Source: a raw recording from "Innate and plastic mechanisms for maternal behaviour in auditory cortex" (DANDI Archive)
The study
Pups away from the nest emit ultrasonic distress calls, and virgin female mice can learn to retrieve them while co-housed with a mother and litter. The authors imaged calcium in excitatory or inhibitory neurons of female auditory cortex during tones, pup calls and calls morphed faster or slower, to ask how much call sensitivity is innate and how experience and oxytocin shape it.

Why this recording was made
It belongs to a series on inhibitory neurons at baseline and after co-housing. This C57BL/6 virgin was co-housed, tested for retrieval every 12 hours, and imaged when she had just begun to retrieve. Prototypical calls (the most common interval between syllables) and non-prototypical calls were played; the session label lists j1a, j8a and j3a. Sound times are not stored. In vivo two-photon imaging, one grey panel; a cell brightens as calcium rises with firing (indicator not named). The clip runs 0 to 58.62 s, 230 frames about 0.26 s apart, from raw frames 946-1179 of 1220. A 5-frame (1.3 s) running mean blurs fast changes; flickering grain is photon noise. No motion or bleaching correction; fixed contrast; scale not recorded; the picture may be rotated or mirrored.

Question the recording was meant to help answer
Do inhibitory neurons change brightness during call playback, which ones, when, and do they change together or separately?

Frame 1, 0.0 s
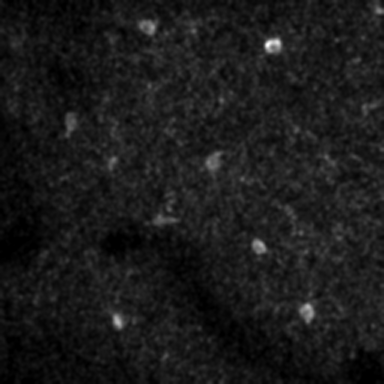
This is a thin optical plane through the auditory cortex of a living virgin mouse who has just begun retrieving pups, with the calcium indicator confined to inhibitory neurons. About ten cell bodies stand well apart, as expected for a minority population embedded in unlabelled excitatory cells. The faint mesh and short beaded threads between them are probably their dendrites and axons, and the dark, branching band below centre is probably the shadow of a blood vessel.

In auditory cortex generally, interneurons are driven by thalamic and local excitatory input and release GABA onto neighbours, shaping how strongly and precisely those cells follow sound. Spikes open calcium channels, so a burst should brighten a soma within a fraction of a second and fade more slowly. Playback of calls with typical and atypical syllable intervals tests whether these cells follow call timing, jointly or individually.

At this moment the cells differ in brightness: the upper-right neuron is strongest, with a dimmer centre that suggests indicator kept out of the nucleus, while the cell at mid-field and several on the left are faint. One frame cannot separate firing from indicator expression or depth, so I take this as a provisional reference, not proven rest.

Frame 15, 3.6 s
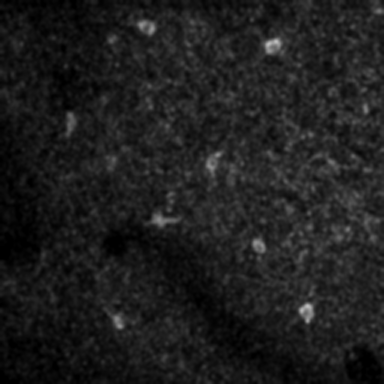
The inhibitory network's fine processes begin to respond together: dendrites and axons across the right half of the field brighten by about a third between 3.1 and 3.6 s, probably because a sound is driving them. Sound times are not stored, but in another recording of this same field the neuropil brightens on a fixed 10.2 s cycle, and by frame count this rise falls on that cycle. Calcium entering many thin processes, through synaptic drive or axonal spikes, would look like this.

The somata do not follow. The upper-right neuron dims from 2.3 s, before the neuropil rises, so its loss cannot be only a reaction to that event. The cell beside the vessel shadow loses its side arm near 1.3-1.8 s and then regains it, and the mid-field cell changes outline; small movements in depth probably explain these, since such shifts alter the brightness of thin structures in other work (PMC7318612). A jolt of the tissue locked to the sound therefore remains an alternative for part of the neuropil rise.

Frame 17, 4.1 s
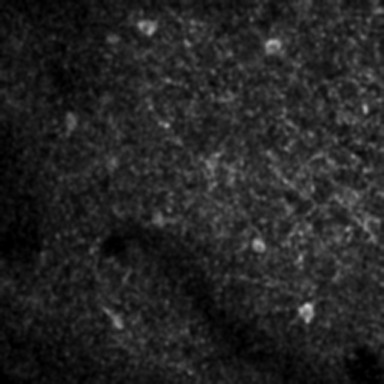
The inhibitory neurons' dendrites and axons reach the peak of a shared rise, about 1.7 times their level at 3 s, while the somata mostly do not join. By 4.1 s the neuropil on the right resolves into long, branching threads, and the field has hardly moved sideways. Calcium entry into fine processes, probably driven by a sound on the 10.2 s cycle, is the simplest reading, because it brightens thin branches across much of the cortex within a second.

Some change of depth still accompanies it. The mid-field soma loses its ringed outline, the cell beside the vessel shadow fades, and the upper-right soma falls further, even though its surroundings brighten; the lower-left cell shows a longer process and a thin process appears above the round neuron right of the vessel. Suppression of the upper-right neuron could add to its loss. In auditory cortex individual interneurons can be raised or lowered by arousal (PMC10216262), so a startle or movement could also contribute. The round and lower-right somata change little, so I see a neuropil response without a clear shared somatic one.

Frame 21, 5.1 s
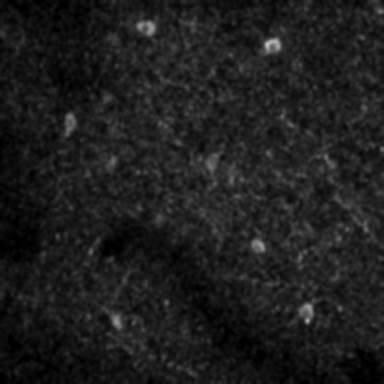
The neuropil of the inhibitory network loses its shared brightness over about a second, as expected when calcium is buffered and pumped out of thin processes after a brief drive. Branching dendrites and axons hold until about 4.6 s, then fade, mostly between 4.6 and 5.1 s, leaving fragments of the longest. The averaging stretches both rise and fall, so the true event was probably shorter.

A small return in depth goes with it. The mid-field soma regains a compact outline, the left-hand soma sharpens and the lower-left cell loses most of its long process, while the upper-right soma begins to recover a bright rim around its dim nucleus. These outline changes are not explained by clearance, so its dimming was probably partly displacement, with some suppression possible. The cell beside the vessel shadow stays faint, so the tissue has not simply gone back to where it was. The round neuron right of the vessel barely changes, giving no sign that the drive that reached the neuropil made it fire.

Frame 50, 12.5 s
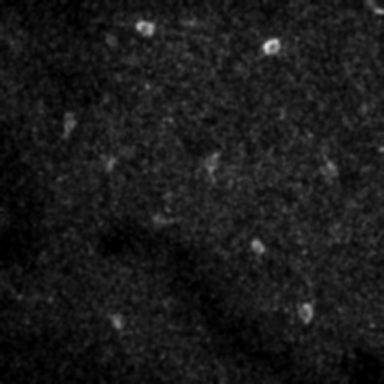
The round inhibitory neuron right of the vessel probably fires modestly near 8 s. Its soma brightens by more than half between 6.9 and 7.9 s and returns by about 9 s, while the lower-right soma rises by about a third over the same interval. Both keep place and outline, and the field hardly moves sideways, so brief calcium entry is a reasonable reading, although a slight refocusing could contribute. It comes midway between the neuropil events expected from the 10.2 s cycle, so it is unlikely to answer a call directly.

Elsewhere, slow drift explains most changes. The long right-hand neurite is largely lost by 6.4 s, other short threads appear briefly, and a dim soma takes shape at its upper end, broadest at 10.0-11.3 s. The cell beside the vessel shadow regains its side arm by about 7.7 s. The upper-right soma dims by about a third near 10.5 s as that right-hand soma peaks, then recovers partly, an exchange that fits tilt or depth better than opposite firing. The left-hand soma fades after about 8.7 s for reasons I cannot separate.

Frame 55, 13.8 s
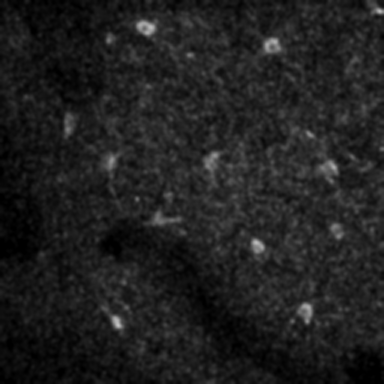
The inhibitory network's fine processes begin to brighten again, about ten seconds after the first neuropil event, which is the interval expected if each follows a sound. Little changes until about 13.1 s; by 13.6 s the right-hand neuropil is already up by a quarter while the field has not moved sideways, so calcium entry is more likely than displacement to have started it.

Somata change at the same time. A soma not visible at 12.5 s emerges to the right of the round neuron and gains a ring-like outline by 13.8 s, the right-hand soma above it brightens, and the cell left of mid-field brightens and shows a descending process. The small cell below and left of the upper-left soma also rises. The lower-left cell regains its long process as the upper-right rim dims, as it did at 3.6-4.1 s.

That repeated dimming could be suppression or a small change of depth locked to the event. The cell beside the vessel shadow now extends arms on both sides, whereas it faded then, so the plane is not identical. The round neuron brightens only slightly.

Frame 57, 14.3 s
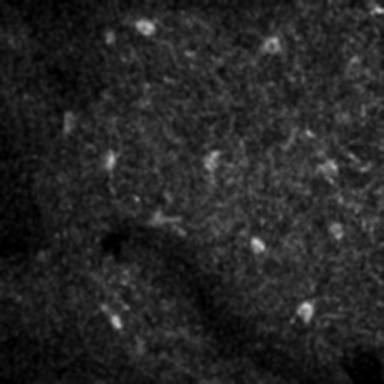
The dendrites and axons of the inhibitory network approach the peak of their second shared rise, probably driven by a sound, as the tissue then begins to move. From 14.1 to 14.3 s the fine mesh strengthens across much of the right half, toward about 1.7 times its level at 13.1 s and as bright as at 4.1 s. The rise began before any sideways movement; several somata now shift together in one direction, so movement follows or overlaps the drive rather than creating all of it.

The cell left of mid-field and the small cell beside the upper-left soma brighten with the neuropil, and these are the better candidates for somatic calcium entry. The upper-right rim fades further, as it did during the first event, through suppression, displacement or both. The right-hand soma dims and looks patchier, and the upper-left soma's dark nuclear centre fills in, which a sliding plane could do without spiking. The round neuron sharpens and the lower-right soma brightens modestly, so any response is selective rather than shared by all somata.

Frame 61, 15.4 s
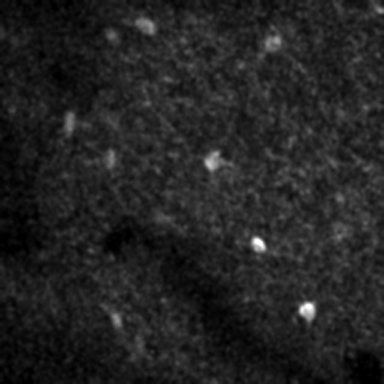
The inhibitory neurons now diverge: tissue displacement continues, but two somata brighten in a way that makes real firing more plausible than before. The round neuron right of the vessel rises steadily from 14.6 to 15.4 s while keeping its compact outline and position, and the lower-right soma brightens alongside it. Both changed little in the first excursion, so shared calcium entry from spiking is a reasonable candidate. Their rise looks gradual, but the averaging would stretch a brief burst.

Meanwhile the right-hand soma and its neighbouring neurites dissolve, the soma that emerged at 13.3 s fades, the cell beside the vessel shadow almost disappears, and the cell left of mid-field loses its descending process. The upper-right soma's ring breaks up by 14.8 s, then returns as a smaller, fuller profile. Such losses fit cells leaving the plane. The same shift could bring the two bright somata into better focus, particularly the lower-right one, whose dim interior fills in, so a call response is still unproven.

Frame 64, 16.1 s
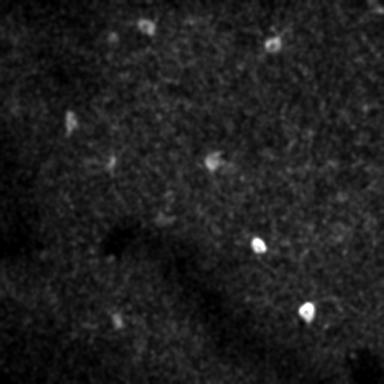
The round neuron and the lower-right inhibitory neuron are probably firing more, since both keep brightening while the tissue starts to return toward its earlier depth. Returning nuclear outlines point to that depth change: the upper-right soma regains its ring and the upper-left soma its dark centre, mainly from 15.6 to 16.1 s, as much of the neuropil fades and the cell beside the vessel shadow faintly reappears.

The lower-right soma develops a small dark centre, probably its nucleus, even as the surrounding cytoplasm brightens. Its earlier filling-in was therefore probably a matter of plane, and the continued rise fits calcium entering through spike-opened channels. A better-centred slice could still contribute, and near-white signal may hide further increases.

The mid-field soma dims slightly and the lower-left cell loses its upper process, so any activation is selective. Two somata rising together could share input, from arousal or sound, but nothing here ties them to a call.

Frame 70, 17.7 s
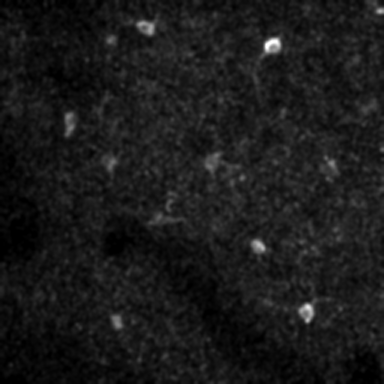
The round and lower-right inhibitory neurons are probably clearing calcium after a shared bout of firing, as the tissue continues returning toward its earlier position. Both somata dim progressively, mostly after 16.4 s, while holding their positions and much of their outlines. By 17.7 s the round neuron has lost about half its peak brightness and the lower-right one somewhat less. A decline over about a second fits pumps and buffers removing calcium once spiking slows, though averaging blurs the true decay.

Displacement contributes but is not a sufficient explanation. The lower-right soma's dark centre widens and thin neurites become clearer beside it, which suggests a changed slice. Yet the neuropil pattern at 15-16 s most resembles that at 4-5 s, when both somata were less than half as bright, so focus alone would not have produced the bout. Its overlap with movement of the field points instead to movement or arousal as a possible shared drive.

The upper-right soma strengthens and gains a descending process by 17.2-17.4 s, the right-hand soma re-emerges from about 16.6 s, and the cell beside the vessel shadow regains its arms. The upper-right brightening could include new calcium.

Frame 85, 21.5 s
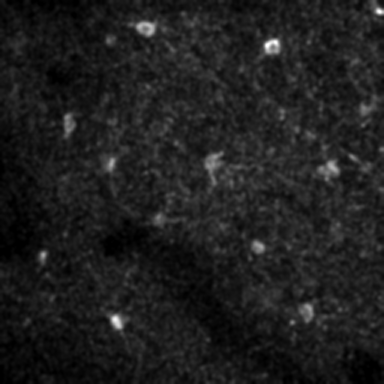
The lower-left inhibitory neuron probably fires, as part of a group that brightens together after a quiet stretch. Its soma more than doubles between 20.7 and 21.5 s while staying compact and in place, so spike-driven calcium entry is plausible. A soma not visible at 17.7 s appears to its upper left over the same half second, and the right-hand soma and mid-field cell also strengthen. These cells could share input, or a tilted plane could expose several at once.

Before this, the round and lower-right neurons finish clearing calcium. The round soma is near its earlier level by about 19 s; the lower-right one holds a shoulder until about 18.7 s, then falls to its pre-bout level by 20.0 s and stays there. That return to rest is what clearance predicts, and the longer tail suggests that the lower-right cell fired longer or cleared more slowly.

A small excursion also passes. By 18.9-19.5 s the right-hand soma and the cell beside the vessel shadow nearly disappear and the upper-right rim dims, while a beaded neurite emerges right of the round neuron. From 20.2 s the upper-right ring strengthens again.

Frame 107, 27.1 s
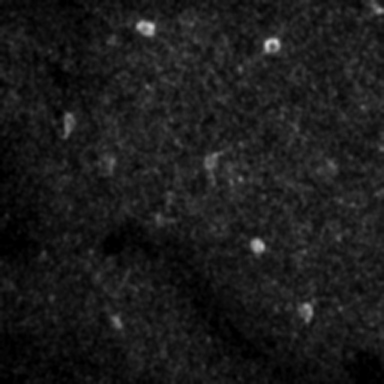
The lower-left inhibitory neuron probably sustains its firing for about three seconds and then clears calcium. It stays bright and compact from 21.5 to 24.3 s, then dims mostly by 26.1 s. The soma to its upper left loses nearly half its brightness by 23.0 s, so the two do not share one time course, which weakens a common tilt as the whole explanation.

The small cell below and left of the upper-left soma then brightens about twofold from 24.1 s, peaks near 25 s and fades by 26.4 s. It also rose with the neuropil near 14 s, and this peak falls roughly where the 10.2 s sound cycle would place a response, although the neuropil barely changes this time. The upper-left soma brightens more slowly and stays up, so focus may help the pair.

The right-hand soma nearly vanishes by 27.1 s, the cell left of mid-field becomes diffuse, and the upper-right ring dims from its peak near 23.5 s, which suggests slow drift. The round neuron creeps up after 25.3 s and rises clearly only at 27.1 s. The lower-right soma stays level, so this beginning belongs to one cell and is probably new calcium entry.

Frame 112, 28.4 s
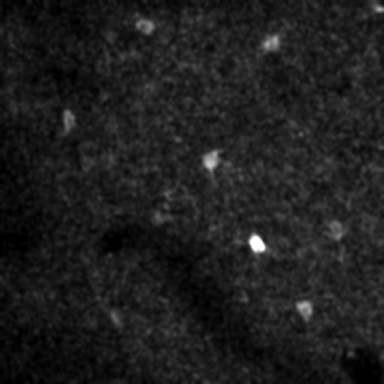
The round inhibitory neuron right of the vessel is probably firing a strong burst, beginning about 27.0 s, as the tissue makes another shift through the optical plane. Its soma roughly doubles by 27.6 s and reaches about three times its resting level by 28.2 s, first as a brilliant rim around a dimmer centre, probably cytoplasm around the nucleus, then as a near-white body. A rise over roughly a second is what the averaging would make of abrupt calcium entry, and saturation hides the true peak. It starts midway between the sounds expected from the 10.2 s cycle, so a direct answer to a call is unlikely.

Displacement is also evident: several somata move together, the upper-right ring breaks up, the upper-left soma dims, and the ringed soma seen at 13.3 s re-emerges right of the round neuron. The mid-field soma's brightening and filling-in could therefore be either plane or calcium. The movement and the burst begin together, which makes movement or arousal a candidate drive.

The lower-right soma stays level until about 28 s and has only begun to brighten, so the round neuron clearly leads.

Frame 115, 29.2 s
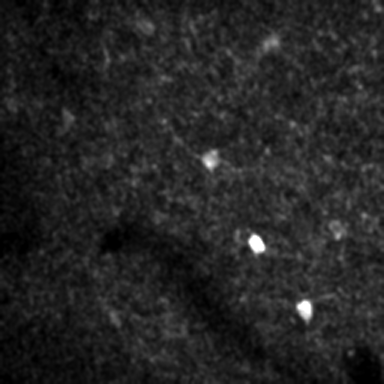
The lower-right inhibitory neuron has probably joined the round neuron in strong firing, about a second later. Its soma brightens steadily from 28.4 to 29.2 s, more than doubling, first as a rim around a dim centre and then as a nearly filled, near-white body, while a neurite to its upper right becomes clear. Keeping its outline through so large a rise favours calcium entry. The round neuron stays saturated, so its firing could be continuing or already easing.

The tissue is also still shifting, farther than in any earlier excursion. The upper-left, left-hand and upper-right somata fade, the cell beside the vessel shadow dissolves, and the mid-field soma exchanges its descending process for neurites on either side. The neuropil brightens too, but off the 10.2 s cycle and with a pattern unlike the events at 4.1 and 14.3 s, so here a new plane or movement-related activity is more likely than sound.

Because this pair again brightens during an excursion, movement or arousal may recruit both cells, although focus could add to the rise. The second's delay means they are staggered rather than locked together.

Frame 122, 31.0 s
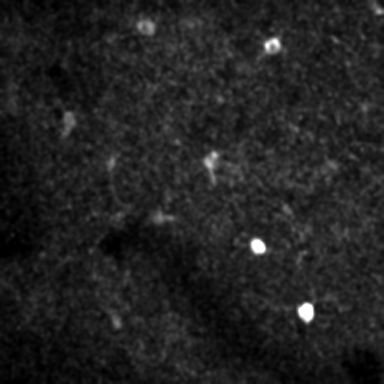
The round and lower-right inhibitory neurons probably hold high calcium through continued firing, or are only beginning to clear a large load, because both stay near-white while the tissue returns toward its earlier depth. The ringed soma right of the round neuron fades by 30.2 s. The upper-right and upper-left somata then regain bright rims around dim nuclei, mostly from 30.5 to 31.0 s, the mid-field soma recovers its descending process, and the cell beside the vessel shadow reappears with its side arm.

That return is a useful control: earlier, when the surrounding neuropil and these outlines looked most alike, both somata were far dimmer, so focus alone cannot explain their brightness now. The round neuron's profile shrinks and eases by 31.0 s, probably early clearance, though saturation blurs it. The other returning somata look much as they did before, so strong activity appears limited to this pair. Movement-linked arousal could have recruited them and outlasted the shift. A call is a weaker candidate, because the bout began midway through the 10.2 s sound cycle.

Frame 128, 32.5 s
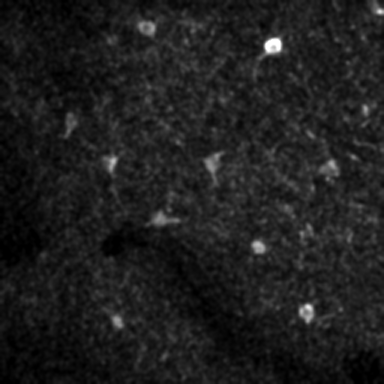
The round and lower-right inhibitory neurons are clearing the calcium from their shared bout as spiking slows, and they do so almost together. The round soma begins to ease by about 31.0 s and the lower-right one just after; both pass half of their peak near 32.1 s. By 32.5 s the round soma is close to rest, while the lower-right one keeps a larger remainder and its dim nuclear centre reopens. The round neuron therefore rose first, and the lower-right one lingers, though saturation hides when each decline truly began.

Tissue movement overlaps but does not produce this fall. The field is nearly back, and the neuropil around the round neuron already resembled its earlier pattern at 31-31.5 s, when that soma was still two to three times brighter than before.

The upper-right neuron now brightens steeply, from about 500 to nearly 800 on the same scale that gave it at most 680 earlier, and regains its descending process. The right-hand soma re-emerges from 31.7 s and the cell left of mid-field fills out, so depth contributes, but a new rise in upper-right calcium is plausible.

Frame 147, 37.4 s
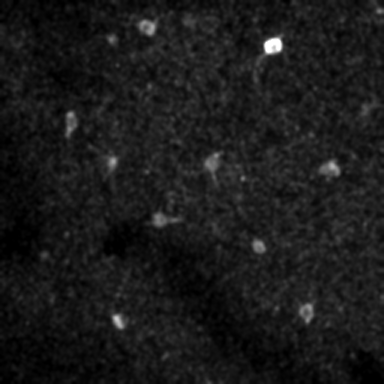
The upper-right inhibitory neuron holds its highest calcium so far, near twice its typical level before 27 s, and this sustained state is the main event. Its soma stays near-white with its descending process visible, apart from a dip at 35.3-36.1 s. The tissue lies about where it did in the first seconds, when this soma was much dimmer, so continued firing is more likely than position alone; a slightly different depth could still add to it.

Around 35 s a second group brightens: the small cell beside the upper-left soma peaks at about three times its level at 33 s, together with the cell left of mid-field and the faint companion of the lower-left neuron. The neuropil rises weakly at the same moment, on the 10.2 s cycle, as the upper-right soma dips. A sound response in a few cells fits, though a change of plane could expose them together.

The round neuron has been at rest since about 33.0 s; the lower-right one clears until about 37 s, reduced to a thin ring. The lower-left neuron brightens by 34.0 s, dips near 36 s and recovers, so its activity is uneven.

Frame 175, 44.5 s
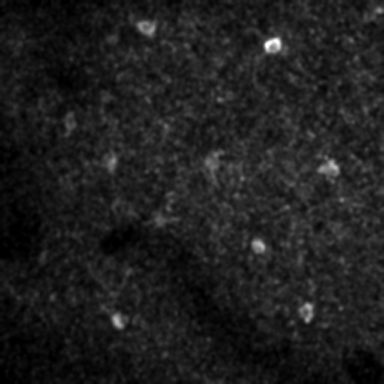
The upper-right and lower-left inhibitory neurons both stay strongly bright through most of this interval, so the network is not at rest. The upper-right soma remains at about one and a half to nearly two times its level before 27 s until 44.0 s. The lower-left neuron climbs from 37.9 s to levels as high as at 22-24 s by 42-43 s, even as the cell beside the vessel shadow and the left-hand soma fade and return. That independence makes sustained firing more credible than depth alone.

Both then fall. The lower-left soma begins to dim by 43.5 s, before the neuropil changes, so its decline is probably clearance at first. From about 44.3 s fine neurites brighten across much of the right half, ten seconds after the previous weak rise and on the sound cycle, while the upper-right soma dims around a wider nuclear centre. The field hardly moves sideways, so a sound-driven rise in the processes is likely, with suppression or a small depth change lowering the upper-right soma, as near 4 and 14 s.

The round neuron shows a small rise near 43.8 s, just before this, and the lower-right one stays level.

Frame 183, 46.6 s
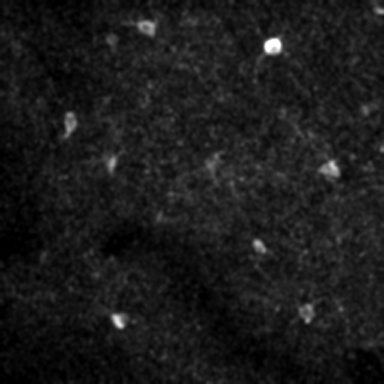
The inhibitory neuropil completes a shared rise and clears, while the upper-right neuron dips and then regains the high level it already held. Fine processes peak near 45.1 s, about one and a half times their level at 44 s, and are back by 46.6 s, a time course that fits a brief sound-driven calcium entry followed by clearance. The upper-right soma falls by about 40% to 45.3 s, then climbs to near-white by 46.6 s. This is a recovery rather than added activity, and its coincidence with the neuropil rise, as near 4 and 14 s, suggests suppression during the event or a small depth change locked to it.

Other cells change separately. The cell left of mid-field brightens and shows a long, curving process at 45.3-45.6 s. The left-hand soma doubles after the neuropil peak, the upper-left soma gains a side process, and the cell beside the vessel shadow almost disappears, so some shift of plane accompanies the recovery.

The lower-left neuron dims until 45.3 s and then nearly doubles, following the same dip and recovery as the upper-right one. The lower-right and round somata drift down slightly, so neither joins.

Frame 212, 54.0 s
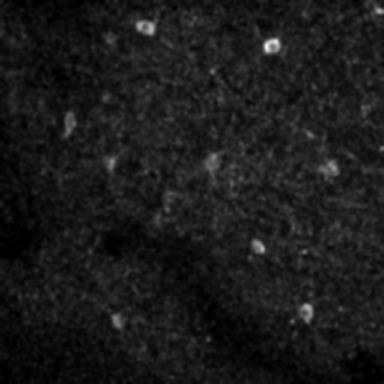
Two inhibitory neurons are candidates for brief firing while the rest drift or settle. The small cell just below and left of the upper-left soma more than doubles by 49.1 s and fades by 51.7 s while its larger neighbour changes little; calcium entry followed by clearance fits. The left-hand soma drops near 48 s, then doubles between 48.6 and 49.7 s and stays raised until about 52.5 s. The peak at 49 s falls midway through the sound cycle, so neither needs a call to explain it, and a small change of depth could expose either cell.

The upper-right neuron leaves its long bright state. Its dim nuclear centre reopens by 47.9 s, its rim stays very bright until about 50-51 s, and it falls by about half from its 46.6 s peak by 53.2 s. A slow decline after sustained firing is reasonable, although its fading descending process suggests some drift.

The lower-left neuron dims steadily, to less than half by 53.5 s. The lower-right one fluctuates without trend, so they do not oppose each other here. The mid-field soma regains its arm, and the cell beside the vessel shadow returns at 49.1-50.2 s, then fades.

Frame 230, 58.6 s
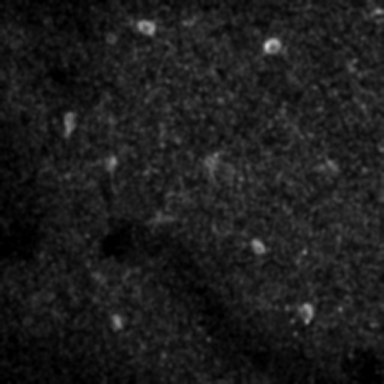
The inhibitory neurons end the clip without a new strong burst, but the neuropil gives one more weak rise, near 55.3 s and on the 10.2 s cycle. As it peaks, the upper-right soma falls by about 40% from its 54.5 s level and then recovers by 57.1-57.6 s, and the small cell beside the upper-left soma brightens slightly. This repeats the pattern seen at 13-15 and 44-46 s, so a sound-related change is plausible, though suppression and a small locked shift of depth remain inseparable.

Elsewhere drift dominates. The right-hand soma holds until about 56.3 s, then dissolves into a faint patch by 57.9-58.6 s, while the cell beside the vessel shadow regains faint arms on both sides. Clearance could dim the soma but would not expose those arms. The lower-left neuron stays at its modest level.

The round neuron stays compact and far below its level at 28-31 s, and the lower-right soma eases slightly. Their staggered bout from about 27 to 32 s remains the strongest evidence for firing by individual cells, with the upper-right neuron's sustained state from 32 to 44 s next.

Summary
Auditory cortical interneurons receive thalamic and local excitatory input and release GABA onto neighbours, and their spikes open calcium channels that brighten the indicator. In this awakening retriever, about a dozen scattered inhibitory somata are seen among their fine dendrites and axons. Three kinds of change overlap. First, the neuropil brightens briefly on a regular cycle: peaks near 4.1, 14.6, 35.3, 45.1 and 55.3 s are spaced by about 10.2 s or twice that, with almost nothing near 24.5 s. Another recording of the same field brightens at the same point of the same 40-frame cycle, so these are probably sound-driven. Second, the tissue moves sideways near 14-17 and 27-32 s, exchanging somata for neurites. Third, single neurons change on their own.

The clearest firing began at about 27 s. The round neuron right of the vessel became near-white by 28.2 s, and the lower-right neuron followed by 29.2 s. Both stayed bright at 31.0 s as other cells regained earlier outlines, then fell to half together near 32.1 s. A weaker rise in the pair at 15-17 s is also probably firing. The upper-right neuron held nearly twice its earlier level from 32 to 44 s, dipped near 45 s, recovered and declined by 53 s. The lower-left neuron was bright at 21.5-24.5 and 38-43 s.

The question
The movie answers this partly. Sound times are missing, but the repeated cycle allows them to be inferred, with onsets near 3.1, 13.3, 23.6, 33.8, 44.0 and 54.3 s. On that reading the network's fine processes probably respond together to some presentations and weakly or not at all to others, from about 1.7-fold at 4.1 and 14.6 s to nearly nothing near 24.5 s. Which presentations were prototypical calls is unknown. The somata mostly respond separately. The small cell below and left of the upper-left soma brightened after all six inferred onsets, most at 35.3 s, but also at 49.1 s off the cycle. The upper-right soma dimmed after five of six, which could be suppression or a small depth shift locked to sound. The round and lower-right neurons fired at 27-31 s, midway through the cycle and during tissue movement, staggered by about a second. Their bout at 15-17 s followed both an inferred sound and movement, so no call response is shown for this pair. Averaging could hide brief or weak responses.

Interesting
The round and lower-right neurons brightened together at 15-17 and 27-32 s, both during tissue movement, and the same pair was bright during the two largest movements in the other recording of this field. Some of that recording's round-neuron rises came without movement, so position is not required. A shared movement or arousal input is likely; in auditory cortex individual interneurons can be raised or lowered by arousal (PMC10216262). Confidence is moderate to high for firing in the later bout and moderate for the link to movement. Recording running, face movement and pupil would test it.

The cyclic neuropil rise reports dendrites and axons of inhibitory cells more than their somata. Confidence is high that it is locked to the recording's trial cycle and moderate that it is sound-evoked calcium rather than a sound-locked jolt. A calcium-independent reference signal and stored sound times would separate these.

The upper-right and lower-left neurons stayed bright for many seconds, which could be firing outlasting single sounds. Confidence is moderate for the first and low to moderate for the second, because depth may contribute. Volumetric imaging aligned to sound times would test it.

